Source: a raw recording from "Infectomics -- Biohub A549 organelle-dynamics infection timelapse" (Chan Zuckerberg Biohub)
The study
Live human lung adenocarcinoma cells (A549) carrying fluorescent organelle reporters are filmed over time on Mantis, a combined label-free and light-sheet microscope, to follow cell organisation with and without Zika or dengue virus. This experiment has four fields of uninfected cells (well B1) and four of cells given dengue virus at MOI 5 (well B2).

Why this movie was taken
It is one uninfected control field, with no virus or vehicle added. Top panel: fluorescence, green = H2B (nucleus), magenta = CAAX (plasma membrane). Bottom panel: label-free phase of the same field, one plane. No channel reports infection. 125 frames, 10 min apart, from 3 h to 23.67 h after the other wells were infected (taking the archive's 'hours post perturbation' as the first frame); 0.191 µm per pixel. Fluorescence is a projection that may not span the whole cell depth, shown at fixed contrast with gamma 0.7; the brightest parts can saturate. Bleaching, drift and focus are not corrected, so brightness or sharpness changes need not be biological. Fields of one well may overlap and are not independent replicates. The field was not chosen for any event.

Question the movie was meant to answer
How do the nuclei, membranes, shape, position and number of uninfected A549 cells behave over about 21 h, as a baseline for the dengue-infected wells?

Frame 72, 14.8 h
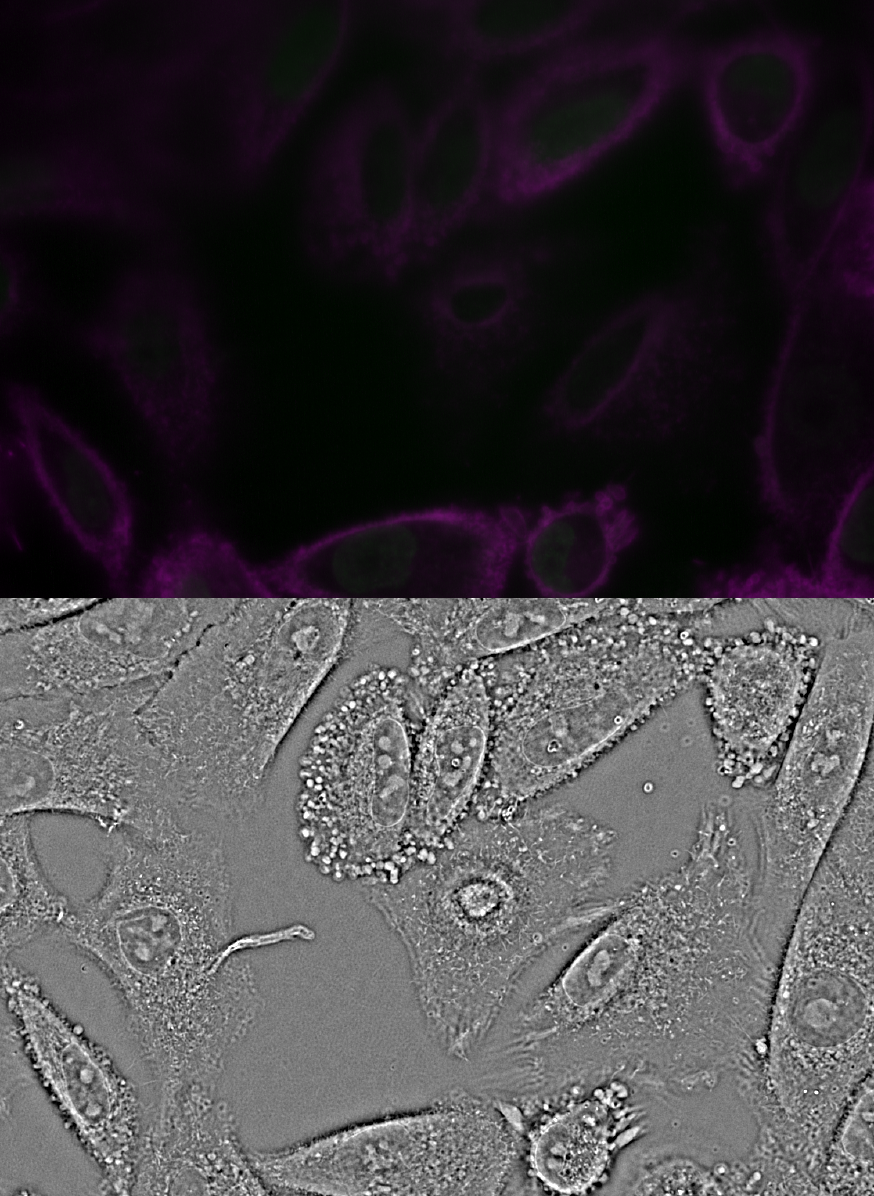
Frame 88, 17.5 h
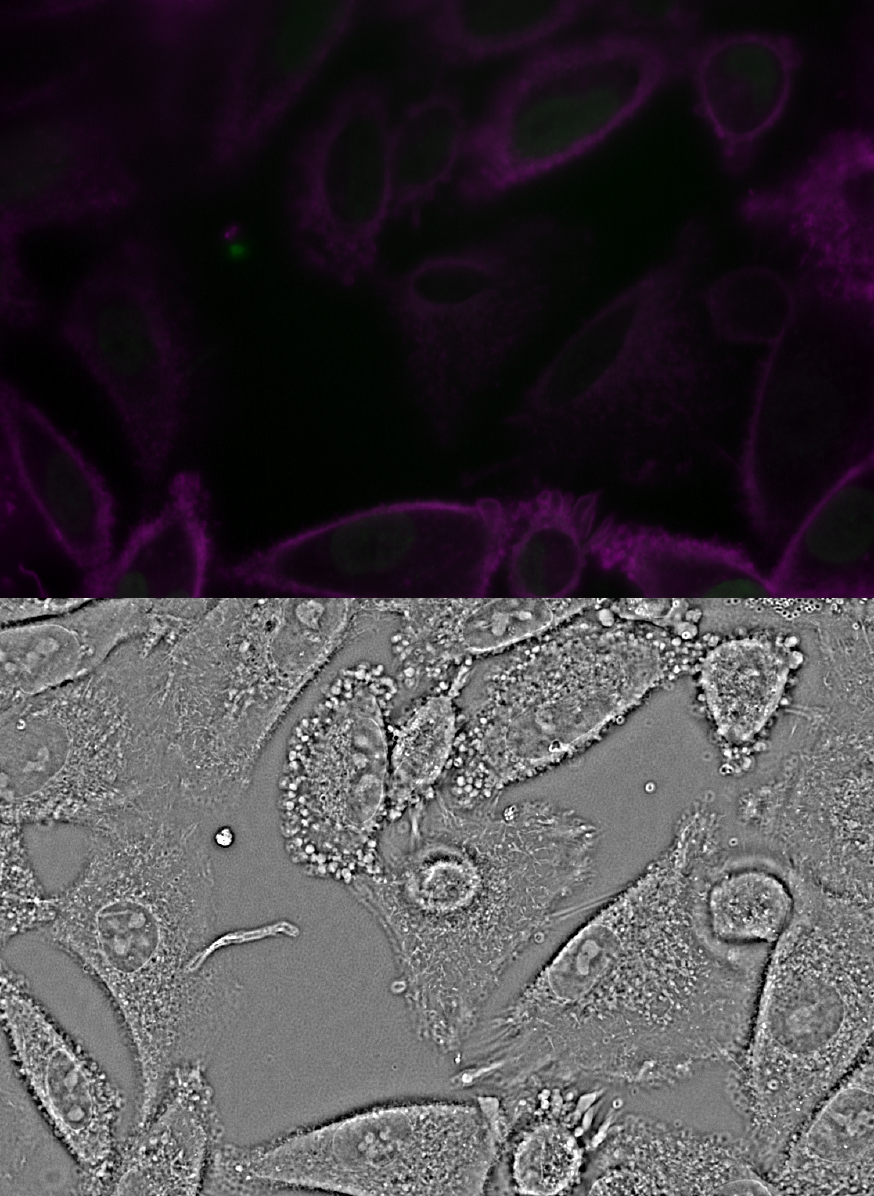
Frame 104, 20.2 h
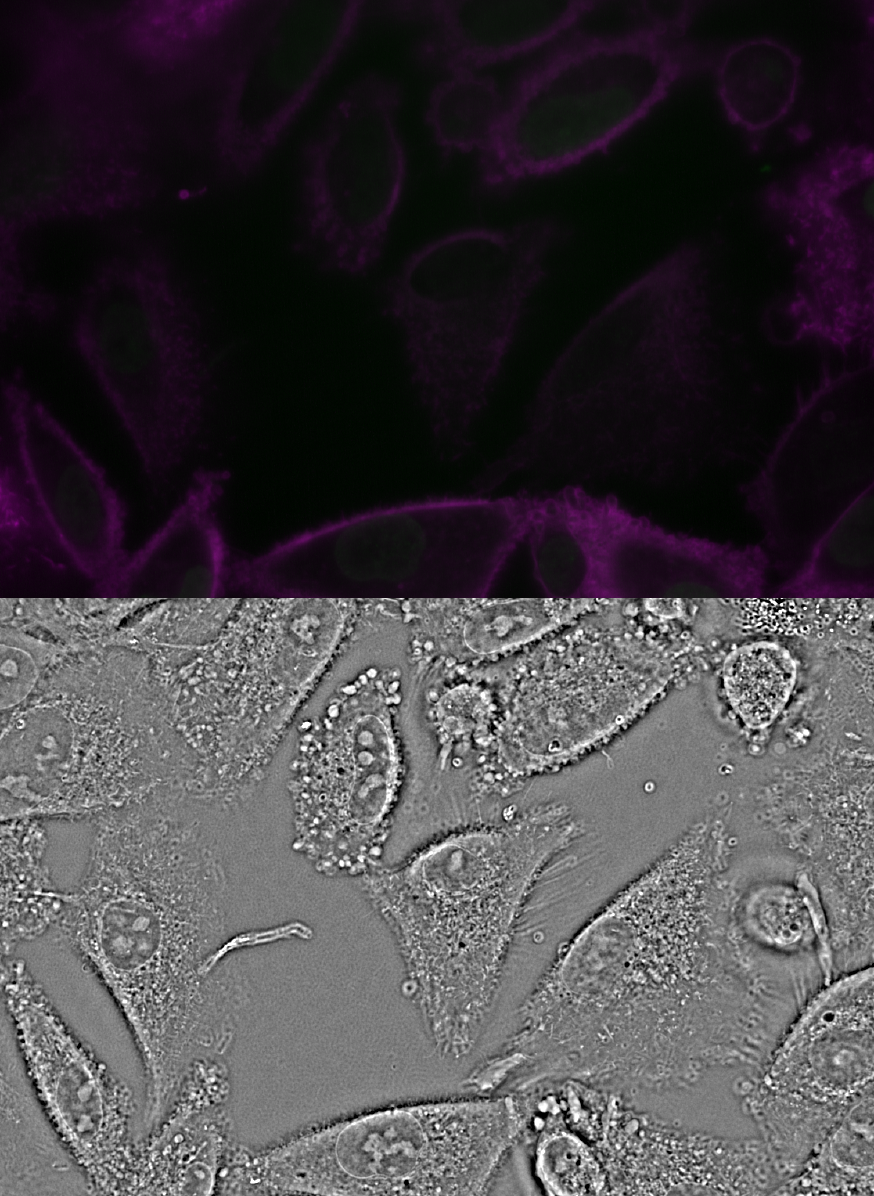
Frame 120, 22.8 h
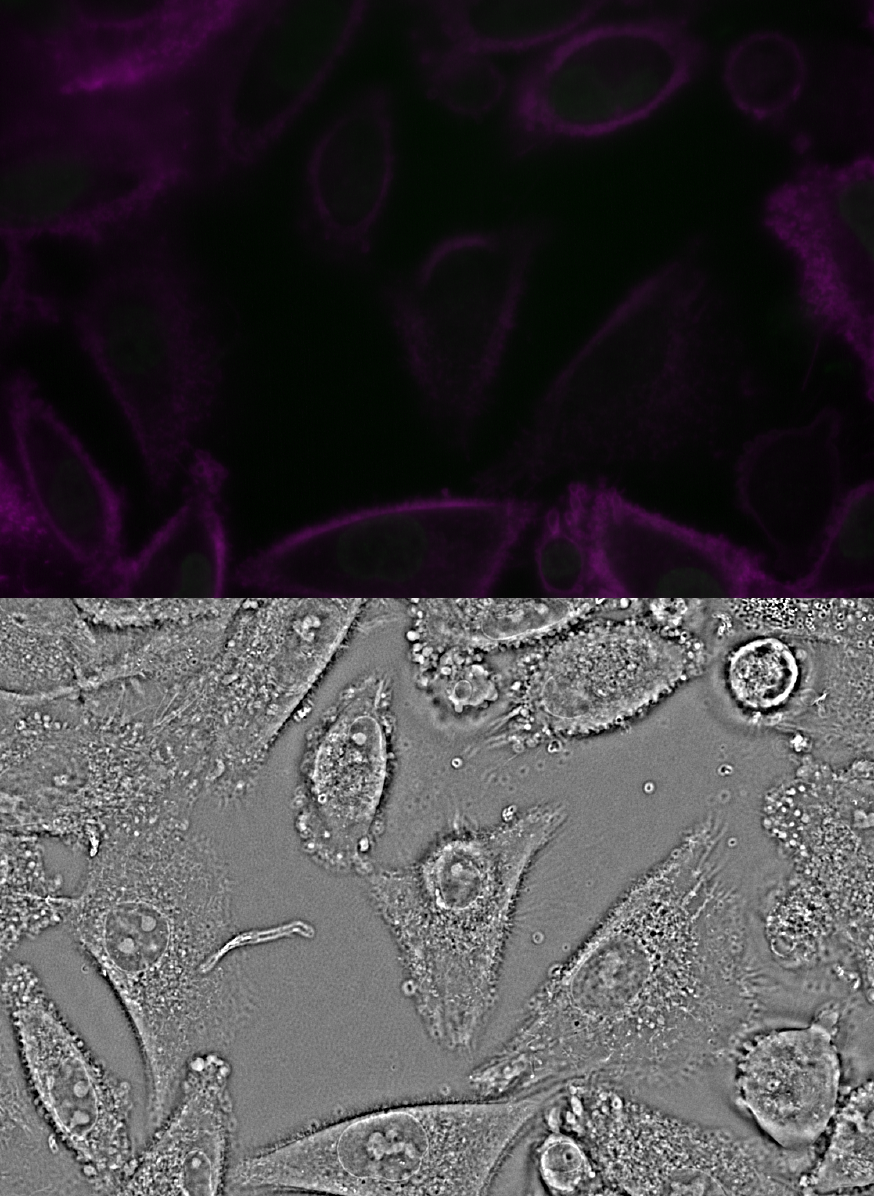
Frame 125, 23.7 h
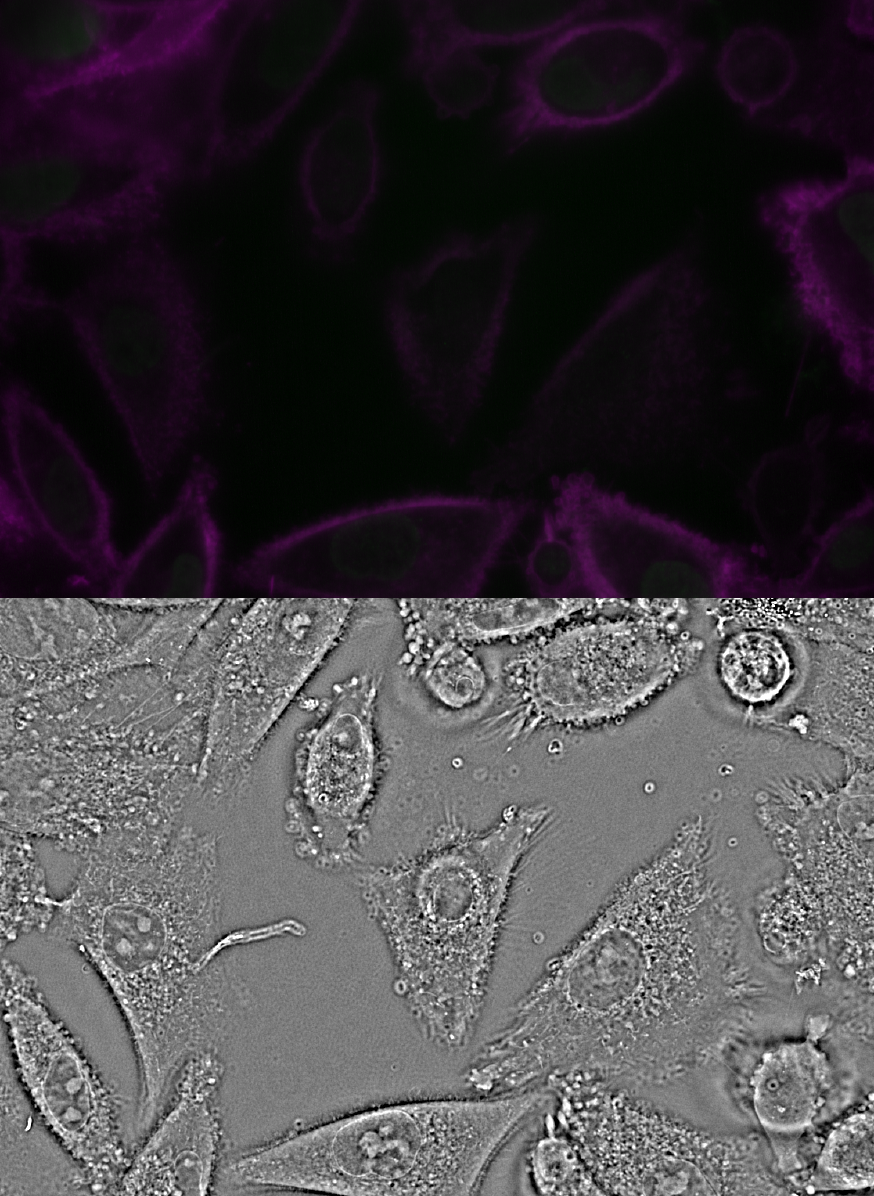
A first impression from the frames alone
Reversible nuclear mound: the nuclear footprint shrinks, widens, shrinks and widens again in a cell that stays attached. Seen: the CAAX-free nuclear outline narrows to a small oval by about 14.7 h with a compact refractile mound in phase, widens to a long low oval by 18.8-20.0 h, returns to a round refractile mound by 21.2-22.8 h and broadens again by 23.7 h. The lamella stays attached throughout, though one side is pulled in after 19.3 h. Inference: slow cycles of cortical or perinuclear tension may raise and flatten the nucleus, or nuclear volume may change. This is slower than the ruffling cycle and unlike one-way apoptotic shrinkage.

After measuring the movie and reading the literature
Shrinking 'nucleus' is a moving optical slice
In one untreated lung cancer cell, the dark oval that seemed to be a nucleus shrinking and swelling is a slice through the cell's domed centre whose outline depends on the height of the imaging plane; later the flat cell visibly pulled in its edges and may have become taller, but height was not measured.

Height, volume and tension could not be measured here, so what follows separates what is seen from what is inferred. It concerns one cell.

A flat A549 cell lies in a gap from about 9 h. Its membrane image contains a dark oval that falls from 325 µm² (f40) to about 55-59 µm² (f72-76) and rises to about 240 µm² by f108. The first reader took it as the nuclear footprint, saw two cycles, and proposed slow tension or volume changes. One narrowing and one widening are in the pixels. The second shrinkage of the outline is not: after f108 the area stays at about 200-280 µm², while the nucleus in phase becomes rounder.

The oval is not the nucleus. It first encloses the H2B nucleus with room to spare, later covers less than half the early H2B area, and is longer than the phase nucleus inside it. In both frames where the fluorescence plane jumps, the oval changes at once (2 of 2): at f66 it vanishes and the whole footprint is sharp, with the small oval back at f67; at f117 it becomes a large triangle. The f66 jump also shows in an uninfected and a dengue field. The oval is where the imaging plane cuts the domed cell centre. A projection that does not span the cell depth, as the record warns, can therefore produce the reported change, and a focus step at f37-46 in 5 of 5 movies probably produced much of the early narrowing.

Retraction is seen: from about f96 the margins draw in, leave fibres, and hand-drawn spread area falls from 1052 to 815 µm² by f102. That the cell also became taller, widening the section, is inferred, about 65%. For it, nucleolus and rim enter the phase plane, and one particle looks equally focused at f62-73 and f107-125 while the section differs three- to four-fold. Against it, the section doubles at f74-96 with spread almost flat, and grows at f102-114 with spread flat; two other particles match less well; and phase does not jump at f66, so debris in phase cannot fix the fluorescence plane. Drift alone remains possible for the widening, about 30%. Flat cells became rings as they retracted in 2 of 3 cells examined in other movies.

The nearest paper opened, PMC8730821, already links nuclear height to spreading. Nothing new is established. This is mainly a sectioning artefact; the archive's 3D phase volume would test the rest.

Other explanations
R1. Slow cycles of cortical or perinuclear tension that raise and flatten the nucleus (first reader): about 4%. Test needed: 3D stack or inhibitor; cannot be run. For: the cell changes in its own way. Against: 0 second shrinkages in the CAAX outline, and the outline is not the nucleus.
R2. Nuclear volume change: about 3%. Test needed: 3D volume; cannot be run. For: H2B area falls from about 165 to 98 µm² over f17-45, a measurement against my reading if taken at face value. Against: dimming and the focus step occur over part of the same time.
R3. Focus and plane drift alone explain the late widening as well (competes with B, not with A): about 30%. For: phase and fluorescence planes are not locked; drift at f74-104; poor match of D1 and D2. Against: the margins visibly retract; the rounded cell at the bottom shrinks in section (134 at f65 to 87 µm² at about f115) while this one grows, although cells of different shape could respond differently to one shift; nucleolus and rim appear in phase while the one clean particle returns to its earlier focus.
R4. Start of apoptosis: very unlikely within the movie. Nucleus intact, cell attached, no blebbing seen in this cell.

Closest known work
Nearest opened: PMC8730821 (Viscous shaping of the compliant cell nucleus; passages only). Same: nuclear height depends on spread area, nuclei follow moving cell boundaries, nuclei round when edges retract. Differs: review, with no optical-section artefact and no A549 movie. 
PMC10165398 (Dynamics of cell rounding during detachment; passages only). Same: interphase cells lose area and leave retraction fibres as they round; height measured. Differs: HeLa, enzyme-induced, minutes.
Abstract only, not opened: PMC4177564 (cell and nuclear geometry correlated; mesenchymal stem cells), PMC4726213 (nuclear and cell height in monolayers), PMC6726894 (nuclear flattening, myosin II and G1-S).
Left as new: nothing established.

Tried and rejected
First neighbour seeds were misplaced; those areas were discarded and rerun. The rerun is still noisy: the upper cell reads 523 µm² at f65 and 182 at f75, and the lower cell could be followed only to f100 (128 to 70 µm²). So a clean neighbour control exists only for the bottom rounded cell. In the rerun the right cell also falls (222 to 112 µm², f65-125). 
Automatic H2B segmentation after f45 jumps to 190-215 µm² because CAAX signal also appears in green; not used. Cumulative phase registration gave no usable drift estimate. Particle focus index against hole area, f65-125: Spearman 0.22, n = 13, too weak to exclude drift, and the index need not be monotonic in focus. Frame-correlation detection of plane jumps was not specific; it did not single out f66 in the main movie, and the jumps were read by eye. Spread areas are hand-drawn polygons.

